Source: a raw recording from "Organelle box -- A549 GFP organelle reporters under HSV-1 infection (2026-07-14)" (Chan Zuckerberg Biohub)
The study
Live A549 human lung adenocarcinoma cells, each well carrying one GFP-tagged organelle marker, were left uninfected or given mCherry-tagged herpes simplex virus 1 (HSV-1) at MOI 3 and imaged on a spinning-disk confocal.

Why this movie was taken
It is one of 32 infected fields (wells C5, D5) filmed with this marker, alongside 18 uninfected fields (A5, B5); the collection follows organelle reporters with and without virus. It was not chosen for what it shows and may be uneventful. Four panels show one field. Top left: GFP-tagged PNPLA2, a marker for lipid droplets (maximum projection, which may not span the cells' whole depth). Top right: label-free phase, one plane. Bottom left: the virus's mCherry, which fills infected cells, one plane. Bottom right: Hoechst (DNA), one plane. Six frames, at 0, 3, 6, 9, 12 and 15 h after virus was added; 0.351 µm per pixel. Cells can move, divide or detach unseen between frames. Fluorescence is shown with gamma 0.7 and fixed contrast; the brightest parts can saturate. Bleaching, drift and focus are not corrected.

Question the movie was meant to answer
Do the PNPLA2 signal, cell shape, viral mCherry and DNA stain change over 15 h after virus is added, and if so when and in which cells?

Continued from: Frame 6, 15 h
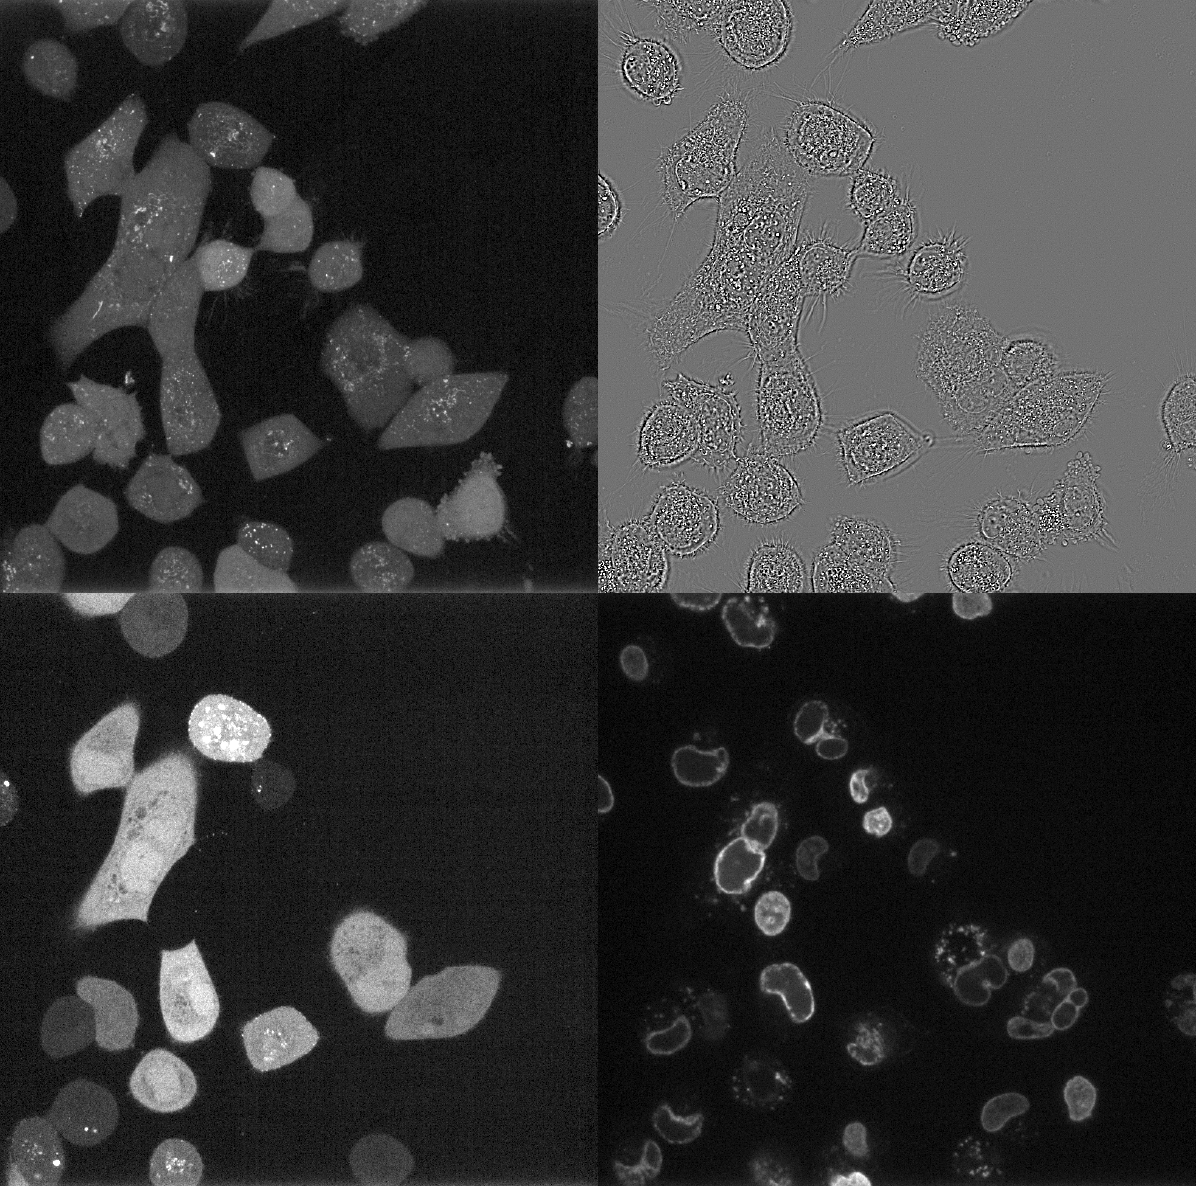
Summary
HSV-1 delivers its genome to the nucleus, where it is transcribed and copied, while the host cell keeps PNPLA2, a fat-releasing lipase, on droplets and in a diffuse pool. At 0 h the cells formed a cohesive sheet with scattered PNPLA2 puncta and mostly smooth nuclei. By 3 h neighbours were contracting and separating, before any detectable mCherry, and one cell was in mitosis. Viral expression became clear in one cell at 6 h, in about ten by 9 h, and in about half or more by 12 h; it intensified by 15 h, when about a dozen cells remained at background. Staggered onset is expected: in another mCherry HSV-1 infection at MOI 5, onset differed between cells by more than 3 h [PMC5671993], and cell-cycle stage, motility and local density help predict it [PMC5676043]. From 6 h strongly rim-bright nuclei became more common than in uninfected fields, and by 12–15 h many strong expressers had hollow nuclei, probably because replication compartments displaced host chromatin. Strong expressers ranged from rounded to flat, so shape did not simply follow reporter level.

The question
This movie answers it for three of the four signals when set beside three uninfected fields. Viral mCherry clearly changes, from one cell at 6 h to a majority by 15 h. DNA stain changes: strongly rim-bright nuclei rise from about one in twenty at 0 h to a quarter at 6 h and half at 15 h, most strongly in mCherry-positive cells, while uninfected fields stay below one in ten; some nuclei change before mCherry is detectable. Shape changes by 3 h and continues to 15 h, in mCherry-positive and mCherry-negative cells alike. Cell cover falls from about 61% to 34%, whereas uninfected fields spread, so contraction goes with the infected wells, although its molecular cause is unknown. PNPLA2 gives no clear virus-specific change: puncta become fewer and dimmer, but their density per cell area also falls in uninfected fields and is no lower in mCherry-positive cells than in their neighbours. The infected cells' shrinking outlines, and probable bleaching, complicate counts per cell.

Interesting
1. Infected cells may fuse. Two flat neighbours separated by a seam at 6 h share one outline and even mCherry at 9 h, and their nuclei, whose chromatin differed then, look more alike by 12 h. Separate rounded cells at 9 h likewise give way to a spindle with several nuclear lobes at 12–15 h. Confidence is moderate; mixing differently labelled cells, or faster imaging with a membrane dye, would test it.

2. The two probable daughters of the 3 h mitosis differ at 15 h: only one is faintly mCherry-positive. They may have inherited different viral loads, or one was infected later. In other work 70% of dividing cells showed no additional viral gene expression after mitosis [PMC5676043], so division may also have delayed it. Confidence is low because tracking is sparse; continuous lineage imaging with labelled viral genomes would test it.

3. An mCherry-negative cell beside the large cell holds clear vacuoles at 9 h, fewer at 12 h. They exclude PNPLA2 and lack a bright coat, so are probably swollen endosomes or macropinosomes. The vacuoles are clear, their cause is not; fluid-phase dextran and endosomal markers would test it.

